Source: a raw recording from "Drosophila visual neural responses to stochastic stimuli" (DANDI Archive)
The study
The authors image neurons of the motion-detection circuit in the optic lobe of living fruit flies by two-photon microscopy while the flies view visual stimuli. They manipulate ion channel expression in single cell types to ask how the timing of excitatory and inhibitory inputs to the direction-selective T4 and T5 cells sets the speed tuning of motion detection.

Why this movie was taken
It is one of many recordings collected to compare the responses of Mi1, an excitatory medulla input to T4, in manipulated and control flies. This female fly has RNAi against the potassium channel slowpoke in Mi1. The single panel shows GCaMP6f fluorescence in Mi1 (brighter when calcium rises). The clip is an unselected excerpt of a longer recording and may be uneventful: 59.69 s, 195 frames, each an average of 4 raw frames (about 0.31 s, assuming 13 Hz; the file's header also says 3 Hz), so fast changes are blurred. The stimulus shown and its times are not stored. Horizontal stripes or uniform flicker are probably stray stimulus light. Frames appear already motion-corrected, which can leave jumps and black margins; 1 px smoothing; fixed contrast; no stated bleaching correction. Scale not recorded; orientation may be rotated or mirrored.

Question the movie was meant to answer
Does calcium in these Mi1 neurons change during the session, and if so where, when and how quickly?

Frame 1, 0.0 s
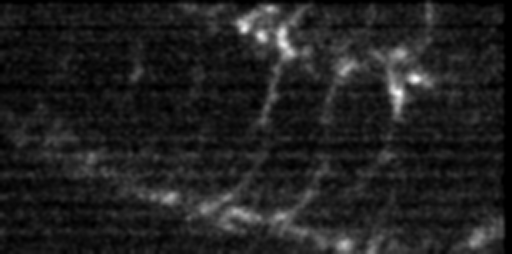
These are Mi1 neurons, columnar cells that repeat once per visual column through the fly's medulla and carry brightness increments toward T4. From other work, L1 inhibits Mi1 with glutamate; when light rises, L1 releases less, Mi1 depolarizes, calcium enters, and its terminals release acetylcholine onto T4 dendrites in layer M10. L1's direct synapse is not the whole story, because GABAergic inhibition also shapes the ON response and cells such as Mi1 keep responding when they alone lose the glutamate receptor GluClα (PMC6845231). Mi1 arborizes mainly in M1, M5 and M9–10. Here, three roughly parallel neurites link bright, knobby arbors at one depth to a thinner, oblique band of varicosities at another, so the plane probably cuts several neighbouring columns across two of these layers; which layers they are cannot be told from this frame alone.

Slowpoke encodes a BK channel that calcium and depolarization open together, letting potassium out to help end a response. Reducing it in Mi1 could prolong or enlarge calcium signals and so shift the timing of T4's excitation, though compensation by other channels could hide this.

GCaMP6f is brightest in the swollen arbors and dim along the connecting neurites. That could mean higher calcium at the synaptic sites, but greater membrane and indicator volume, uneven expression or focus would look the same. One frame thus gives a starting level, not evidence that the cells are resting or responding.

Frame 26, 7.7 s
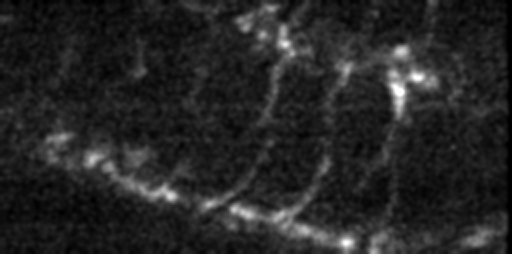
Mi1 calcium may have changed over these 8 s, but the clearest changes look more like the tissue shifting in depth. Two neighbouring columns' knobby arbors and upper neurites brighten by 1.2 s, are highest at about 3–4 s, then fall to or below their starting level by 6.5 s. The third column's arbor dims slightly at first, and the oblique varicose band fades; both then climb, the band returning by 5.2 s sharper and more continuous, with extra varicosities at its far end, and the third arbor passing its starting level by about 7 s.

A depolarization spreading through Mi1 should tend to raise calcium in both arbors; here one set of arbors gains as the band loses, and different stretches of neurite come into view. A tilting or sliding brain would do that. Layer-specific or column-specific calcium remains possible, especially since the probable stray stimulus light changes near 4 s from fine, regular stripes to a haze that jumps from frame to frame, so the visual input has probably changed too. The seconds-long plateau therefore cannot be credited to slowpoke loss.

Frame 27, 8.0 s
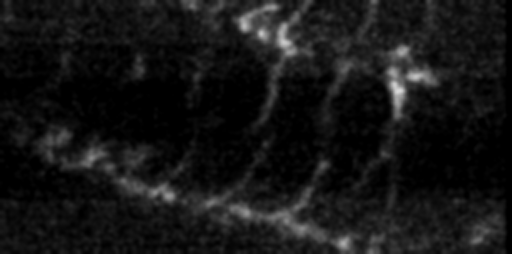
Mi1 shows no clear calcium event shared by whole cells in this 0.3 s step. The oblique varicose band loses about a third of its signal, and the cell-free tissue around its upper side darkens too, in a horizontal zone with straight edges that ignore cell boundaries. That zone is probably stray stimulus light, but the band dims by more than the haze around it, so lost light alone does not explain the drop.

The tissue has probably also shifted in depth. The band's varicosities soften, while a fourth column's thin neurite becomes traceable down to the band and another column's neurite appears above its arbor. The middle and third columns' upper arbors dim as well, but the first column's looks sharper and at least as bright as before, so the cells are not all losing calcium together.

If the light step is real, the fly's visual input has just changed. Mi1 is an ON cell, so a light decrement in its receptive field should lower its calcium, and GCaMP6f could show part of that within one averaged frame. A drop in the band and in some columns thus remains possible, but this step says nothing about slowpoke.

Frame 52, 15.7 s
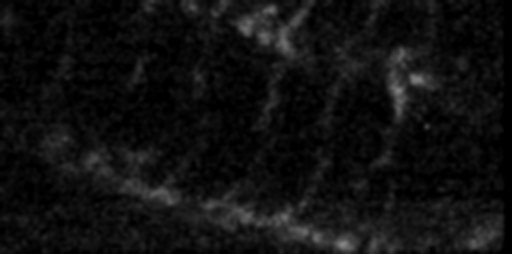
Mi1 now gives a better hint of a visual link, though calcium and tissue movement remain entangled. From about 9 to 14 s, narrow stripes suggest a second stretch of the earlier stimulus light. The first column's upper arbor climbs while they last, peaking around 12.0 s, as the third column's arbor and the oblique band fall unevenly. At 12.9 s all arbors and the band drop together for one or two frames, and the first arbor springs back by 13.5 s. Once the stripes give way to irregular haze at about 14 s, the third arbor and band partly recover while the first arbor dims.

A similar opposition accompanied the first striped stretch, so two episodes weaken the idea of random drift. Neighbouring columns view different points and could respond oppositely, but a fly straining against its mount as the pattern changes could also tilt the brain, and softening arbors favour that.

Two further dips are shared by all columns and both layers, at 14.8 s and again at 15.7 s, when both upper arbors and most connecting neurites are dimmer than at 8.0 s. Calcium falling across Mi1 as the haze darkens would fit, as would a brief loss of focus. Averaging hides responses to individual light changes, so slowpoke's effect on timing remains unreadable.

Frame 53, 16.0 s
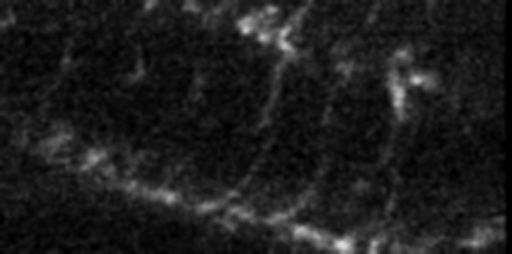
Mi1 brightens in both layers within one 0.3 s step, as a calcium rise spreading through whole cells might do. The first and third columns' upper arbors each gain about 60%, the middle arbor gains at least as much, and the oblique band's varicosities gain from about a half to nearly double along its length. The cell-free haze brightens at the same moment, so if it is stray stimulus light an ON cell would be expected to respond.

Refocusing probably adds to the gain. The varicosities become crisper, and the first and third columns' neurites can now be followed down to the band, while the neurite between them takes a different course near the band. Calcium can brighten a neurite but cannot reroute it, so the plane has probably moved a little. Yet the overall arrangement of bright and dim parts changes only modestly, which fits one gain across the cells better than a large change of depth.

This rapid recovery shows that the dimming at 15.7 s was brief. GCaMP6f is fast enough for a real ON response to supply much of it, but without stimulus times or a steady plane its size, and any slowpoke effect, cannot be separated out.

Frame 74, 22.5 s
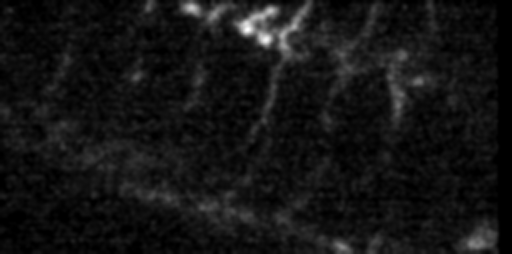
Mi1's two layers diverge for a third time, and brain movement is again the better explanation than a calcium response. The oblique band and third column's arbor are strong until 18.8 s, through a stretch of irregular stray light. As probable stimulus stripes appear the band dims by 19.1 s, and the first column's upper arbor nearly doubles by 19.7 s and peaks at 21.8 s. The third arbor holds until about 20 s before fading. By 22.5 s most of the band is faint and blurred and the third arbor is dim, while the first column's upper neurite is crisp.

A widening blank margin from 20.3 s shows that motion correction was following a sideways slide, so a depth shift at the same time is likely. The stripes weaken briefly in this frame, but the striped stretch itself has lasted since about 19 s, some 10 s after the previous one began. The same opposition in three successive striped stretches strengthens the link to the stimulus, whether through Mi1's responses or through the fly reacting to the pattern.

The first arbor's gain within about a second could include an ON response, since GCaMP6f is fast enough. Its own neurite brightens much less, though, and one column in a moving plane cannot reveal slowpoke's effect.

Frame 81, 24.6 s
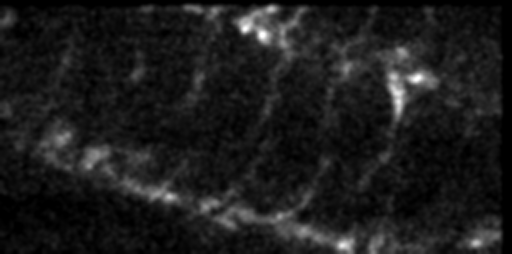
Mi1 brightens in both layers after 24.0 s, the time course a calcium rise through whole cells could give, but returning focus probably explains much of it. The oblique band recovers modestly by 23.4 s, while probable stimulus stripes are present and the first column's arbor is peaking. Arbors and band dim at 24.0 s once the stripes are gone, then the band and third column's arbor climb steeply by 24.6 s, and the first arbor partly recovers. Band and first arbor thus rise together twice, so their opposition is not strict.

The band also sharpens, and the third column's neurite can be followed farther toward it, while the first column's neurite stays dimmer than at 22.5 s. Shifting blank margins show that motion correction is still tracking movement.

The third arbor's gain within about 0.6 s is fast enough for GCaMP6f reporting an ON response, perhaps local to that column. Without stimulus times or stable focus, it remains only a candidate and cannot reveal slowpoke's role.

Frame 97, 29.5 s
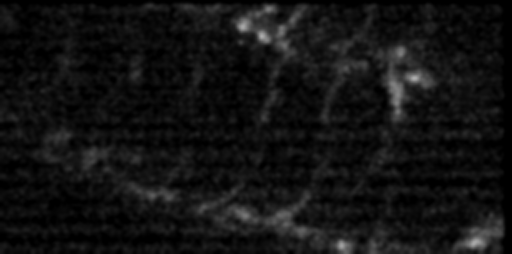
Mi1 holds a fairly steady signal for about 4 s, then loses much of it in every column and both layers at once. The third column's arbor and the oblique band stay bright to 28.9 s with modest fluctuations, while the stray light is irregular rather than striped. The first column's arbor, dim through this plateau, brightens at 29.2 s as stripes return.

By 29.5 s, in a single 0.3 s step, the first and third arbors and the band each lose about 40%, and the middle arbor more than half. The relative brightness of arbors, neurites and band hardly changes in that step, and the neurites can still be made out. A tilt should trade one structure against another, so this shared loss fits a fall in calcium across Mi1 better than the earlier oppositions did, although a short loss of focus or motion within the averaged frame could imitate it. Over the longer stretch from 28.6 s the plane has probably shifted too, because a neurite curving into the band beneath the third column has almost gone.

The drop comes just as the light changes from irregular to striped, which supports a stimulus link. It is slow enough for GCaMP6f to follow, but without a control or stimulus trace it says nothing about slowpoke.

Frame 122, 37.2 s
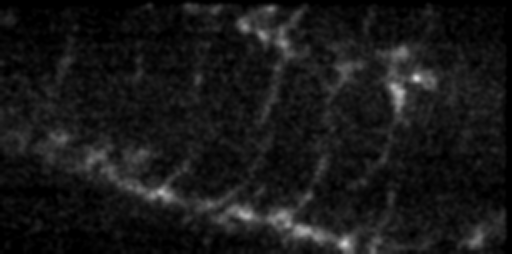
Mi1 gives one of its better candidates so far for a calcium change shared by both layers. All arbors and the band rebound by 29.8 s from the previous drop. While probable stimulus stripes last, the first column's upper arbor brightens to a peak near 32.0 s and another at 33.8 s, and parts of the oblique band brighten with the first of them. The band collapses at 32.3 s and stays weak. The stripes end near 34.2 s, and by 34.8 s, when the cell-free haze is darkest, every arbor has dimmed. By 36.0 s, with the haze brighter, both layers have recovered together. They sag once more at 36.6 s, and the band and third column's arbor are moderately bright again at 37.2 s while the first arbor stays dim.

A short neurite joining the band stays recognizable from 34.8 to 37.2 s, so refocusing alone explains the first rebound less well. Calcium could fall when the screen darkens, then recover as Mi1 depolarizes. Movement still contributes, because the arrangement of bright structures changes as the stripes end and the middle neurite changes between 36.0 and 37.2 s.

Dimming and rebound also came near 16 and 24 s, soon after the stripes gave way to irregular light. Slowpoke's contribution remains unreadable without stimulus times and a control.

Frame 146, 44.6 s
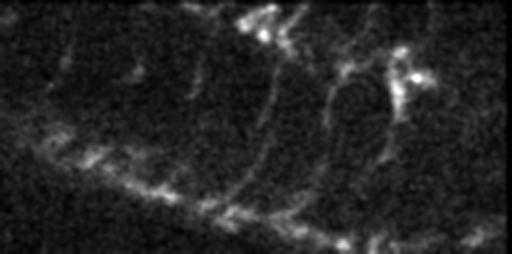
Mi1 dims and rebounds once more, and the timing now looks regular enough to favour a stimulus-locked response over random drift. Probable stimulus stripes have come back about every 10 s, each time for roughly 5 s, alternating with about 5 s of irregular light.

At 38.5 s, as the stripes are about to start, both layers lose about 40% together while the background is at its darkest, and the arbors lose more than the background does. The relative brightness of arbors, neurites and band is almost unchanged, and the neurite curving into the band beneath the third column is still traceable, so a shift of plane explains this fall poorly. By 39.1 s, with the stripes begun and the background brighter, both layers have more than doubled, and the band is at its strongest so far. A fall in Mi1 calcium as the screen darkens and a rise as it lightens would give this, as expected of an ON cell.

During the stripes, the first column's arbor brightens steeply by 40.9 s and the middle arbor peaks at 42.2 s while the band fades. The curving neurite has vanished by then, so the plane has shifted too. All arbors dip at 43.1 s, then rebound with the band by 44.6 s along largely unchanged upper neurites, which fits renewed calcium entry. Slowpoke's effect still needs a control.

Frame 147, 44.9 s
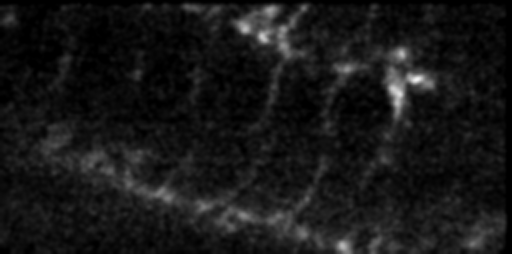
Mi1 loses part of its rebound within 0.3 s, most strongly in the oblique band, and falling calcium is a likely contributor. The band's varicosities lose about a third of their signal along its whole length, while the first and third columns' upper arbors lose 15–20%. GCaMP6f can begin to report a calcium fall this quickly, and a brief ON response should decay.

The cell-free tissue darkens by more than half, which suggests that the screen has just dimmed. The loss of that haze is too small to account for what the cells lose above it, so a response to less light is possible. The plane has probably also shifted: one of the band's bright, elongated varicosities gives way to a fainter, patchier outline, while the middle column's lower neurite becomes thinner and crisper where it meets the band. Softening elsewhere makes a local tilt more likely than uniform defocus, and a tilt would also explain why the band loses more than the arbors.

One step of decay cannot show whether slowpoke loss prolongs Mi1's response.

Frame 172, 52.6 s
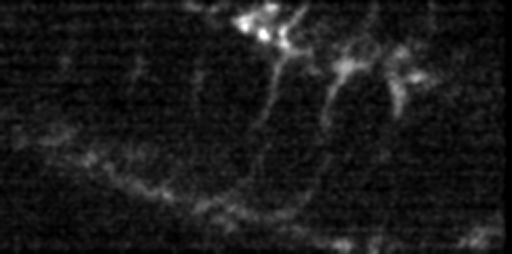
Mi1 repeats its roughly 10-s cycle, strengthening the case for stimulus-locked calcium, though not excluding stimulus-locked movement. Arbors and band fluctuate, with the first and middle arbors weak near 46.5 s, then strengthen to 47.4 s as the background brightens.

At 47.7 s both layers lose about a third in one step as the background darkens, with the cells' relative brightness almost unchanged. After a partial recovery they fall further, to a low at 48.6 s, just before stripes appear, as at 38.5 s. The arbors lose more than the background, and their upper neurites remain traceable. Mi1 calcium probably drops as the screen darkens. Both layers about double again by 49.2 s as the stripes begin.

The first column's arbor is brightest near 50.5 s. The middle arbor and its upper neurite then jump within one step at 51.7 s, by 60% or more, and stay high to 52.6 s along a nearly unchanged course, about 10 s after the middle arbor's peak at 42.2 s. That suits a column depolarizing as light reaches its receptive field. The third arbor and band are dim by then, which could mean different receptive fields or a repeated tilt; the third column's lost lower neurite, and a plane closely matching that at 42.2 s, favour some tilt. Slowpoke's effect remains unreadable without a control.

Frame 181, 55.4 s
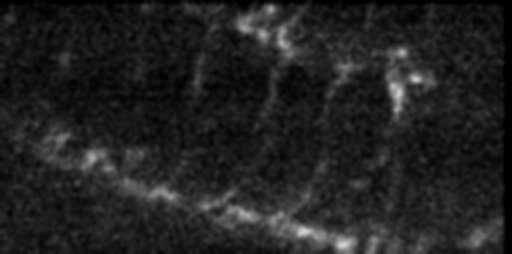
Mi1's layers trade places as the stimulus stripes end, and a tilting brain explains this better than one calcium change spreading through whole cells. The first column's arbor reaches a peak at 53.2 s, with the middle arbor also high, and both stay bright late into the striped stretch. The stripes are gone by 54.2 s, when the oblique band is already recovering while the first arbor is still bright. That arbor and the middle one then drop by 54.5 s and stay low, while the third column's arbor gains slightly at 54.8 s and clearly by 55.4 s, when the band brightens strongly too, most of all near the third column.

The middle arbor's loss could include calcium falling after an ON response. The band also gets crisper, however, and a short side branch and fragments beneath the third column come into view, so refocusing contributes to its gain. Uneven background light at 54.5–54.8 s adds uncertainty.

The handover again comes about 10 s after the last one. All three arbors dip together at 55.1 s and rebound at 55.4 s as the background brightens, but the band does not dip with them, so this is weaker evidence for a fall through whole cells. The cycle therefore supports coupling to the stimulus more than it supports calcium specifically, and slowpoke's effect on decay cannot be read from it.

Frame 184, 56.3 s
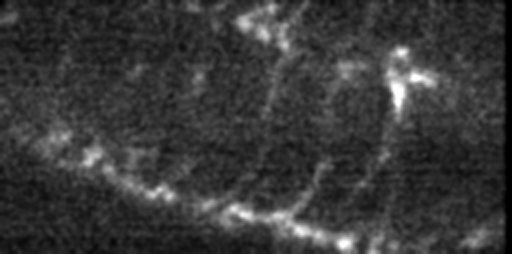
Calcium may be rising in the third column's Mi1, the strongest gain here, but light and focus both contribute. Its upper arbor is already brighter at 55.7 s, when the cell-free tissue is darker, so added light cannot explain that first step. It dips at 56.0 s, then reaches its highest level by 56.3 s as light raises the background across the field. The arbor gains more than the background, so a local ON response could add to it.

The plane is still unsteady. At 55.7 s most columns' neurites become crisp, and the fragments beneath the third column join into one neurite curving toward the band, so the fragments I noted at 55.4 s were probably parts of it. That neurite fades at 56.0 s and returns by 56.3 s, while the middle column's upper neurite nearly disappears and its lower stretch stays visible, which favours a tilt over calcium alone.

Both layers also strengthened with brighter background near 47 s, consistent with the cycle, but slowpoke's role remains unreadable.

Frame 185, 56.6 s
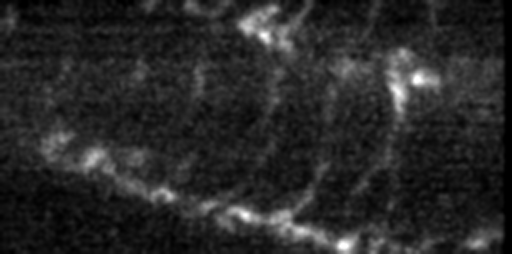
Mi1 shows no convincing calcium event in this 0.3 s step: the third column's candidate rise partly reverses as the cell-free tissue darkens. The stem of its upper arbor loses nearly a fifth of its signal above the haze while a side knob stays bright. The oblique band and first column's arbor change little overall, so there is no sign of a calcium fall shared by whole cells. The haze makes up only part of the arbor's brightness, so the peak at 56.3 s was not merely stray light; a small local decay could add to the stem's loss, but the steady side knob on the same arbor argues against a large one.

The plane has probably shifted again. The middle column's upper neurite, nearly lost at 56.3 s, can now be followed from its arbor almost continuously to the band, and thin neurites of other columns appear beyond the third arbor. Less background light improves contrast but would not by itself reveal these segments so selectively. Such a brief partial drop cannot show how slowpoke loss affects Mi1's decay.

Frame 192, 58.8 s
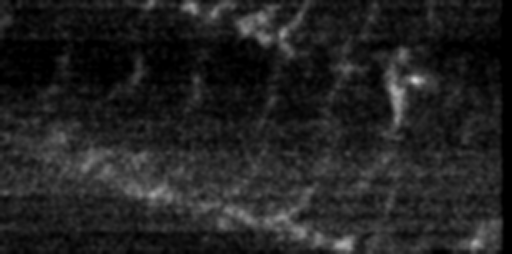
Mi1 dims in both layers by 58.8 s, about 10 s after the collapse at 48.6 s and 20 s after the one at 38.5 s, so the fall recurs on the cycle's schedule. The third column's arbor and neurite strengthen at 56.9 s, slip back by 57.2 s, then only fluctuate, while the oblique band weakens unevenly to 57.8 s and partly recovers by 58.5 s. The main drop takes a single 0.3 s step.

Mi1 calcium probably falls as the screen darkens, since L1 would then release more glutamate and inhibit it. Stray light cannot explain all of it: the band's varicosities lose signal although the tissue around them stays hazy. Yet the band also blurs, the third column's neurite breaks up below its arbor, and other columns' short neurites become crisper, so a tilt contributes. A third repeat strengthens locking to the stimulus, but movement could be locked too, and slowpoke's effect still needs a control.

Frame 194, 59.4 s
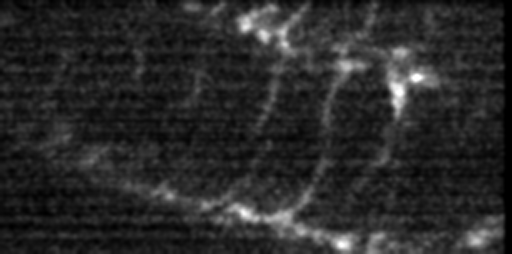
Mi1 brightens in both layers within 0.6 s of the dip, as an ON response could, but a sharper, shifted plane accounts for much of it. The third column's side knob gains first, by 59.1 s; its stem and the first and middle columns' arbors then jump by 59.4 s. The tissue between cells has lost its haze around the oblique band, so added light cannot explain the band's gain there. The middle column's neurite, however, goes from fragments to a nearly continuous process reaching the band, while the band's far end fades, which points to tilt.

The dips at 38.5 and 48.6 s also rebounded within about 0.6 s as stripes began, so the speed and timing of this recovery repeat and do not by themselves argue against calcium. The arrangement of bright structures changes more here than in the rebound at 39.1 s, so movement probably supplies a larger share this time. Probable stimulus stripes are back on schedule, so the minute supports recurring, stimulus-linked signal changes in Mi1, some quicker than a second. How much is calcium stays unresolved, and slowpoke's effect needs control flies and stimulus times.

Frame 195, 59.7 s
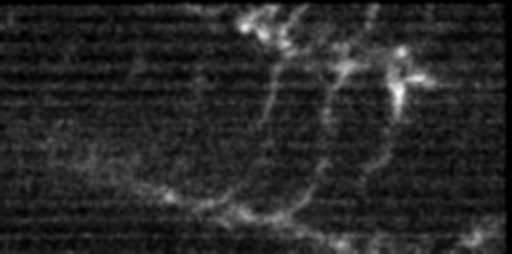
Mi1 loses brightness mainly in the oblique band within this last 0.3 s, while the first and third columns' upper arbors largely hold theirs, so calcium is not visibly falling throughout the cells. The band's brightest varicosity, between the first and middle columns' neurites, fades and softens even though the stripes have strengthened. Added stray light cannot cause that loss.

Changing focus probably explains most of it. The middle column's neurite, nearly continuous at 59.4 s, breaks up midway, while the third column's lower bend and the first column's junction with the band become easier to follow. A local calcium fall in the band could contribute, and the band has faded during earlier stripe periods too.

The band's gain at 59.4 s was therefore brief and probably owed much to a favourable plane. The minute ends with recurring, probably stimulus-linked signal changes, but their calcium share and slowpoke's effect remain unresolved.

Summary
Mi1 neurons repeat once per medulla column and carry brightness increments to T4. From other work, rising light lowers L1's glutamate release, so Mi1 depolarizes, calcium enters and GCaMP6f brightens, with GABAergic inhibition also shaping the response (PMC6845231); slowpoke BK channels could help end that response. Here several columns' knobby upper arbors connect by thin neurites to a varicose band in another layer.

The probable stray light alternated between about 5 s of steady, fine stripes and 5 s of irregular flicker, repeating every 10 s, and Mi1 signals followed this cycle. The band and third column's arbor were brighter during flicker, while the first column's arbor, and more weakly the middle one, were brighter during stripes. The set of structures in view switched back and forth on the same schedule, so a stimulus-locked tilt of the brain is mixed into this alternation. On top of it came dips of about 0.3–0.6 s shared by all columns and both layers, notably at 15.7, 29.5, 34.8, 38.5 and 48.6 s, followed by equally quick rebounds.

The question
Probably yes, though how much of each change is calcium is unresolved. The best candidates are the shared drops at 29.5, 38.5 and 47.7 s, when every part of the cells lost about 35–40% in one 0.3 s frame with the pattern almost unchanged, and the doubling by 39.1 s. During flicker, the upper arbors also tended to brighten about one frame (0.3 s) after brighter stray light, a delay that added light itself would not give; the correlation is modest (0.3–0.5), and the band changed in the same frame as the light. Three other recordings from the study, two controls and one slowpoke RNAi, show a similar 10-s cycle with both layers rising and falling together, which makes a visual origin likely. Movement, frame averaging and missing stimulus times leave the decay, and any effect of slowpoke RNAi, unreadable.

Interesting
1. The band and the first column's arbor change in opposite directions through the cycle. Mi1 calcium might be regulated separately by layer, but the layers move together in the other recordings and the plane here shifts with the stimulus, so a tilt is more likely (low confidence in calcium). Volume imaging with a calcium-insensitive red marker in Mi1 would separate them.

2. The middle arbor peaked at 42.2 s and jumped again at 51.7 s, staying high for about 2 s while the third arbor and band were dim. The columns may view different parts of the stimulus (low to moderate confidence; the plane is nearly the same on both occasions, so a repeated tilt could mimic this). Mapping each column's receptive field with small flashes, then predicting its response order, would test it.

3. Both layers dimmed together in dark moments just before several striped stretches (38.5, 48.6 and 58.8 s) and rebounded within 0.6 s. Screen darkening could lower Mi1 calcium through L1, or the fly may move when the stimulus changes (moderate confidence in recurrence, low to moderate in calcium). A photodiode trace and body camera, with the stimulus shown to flies whose photoreceptors are silenced and to flies expressing only a calcium-insensitive marker, would help distinguish visual responses, behaviour and stray light.

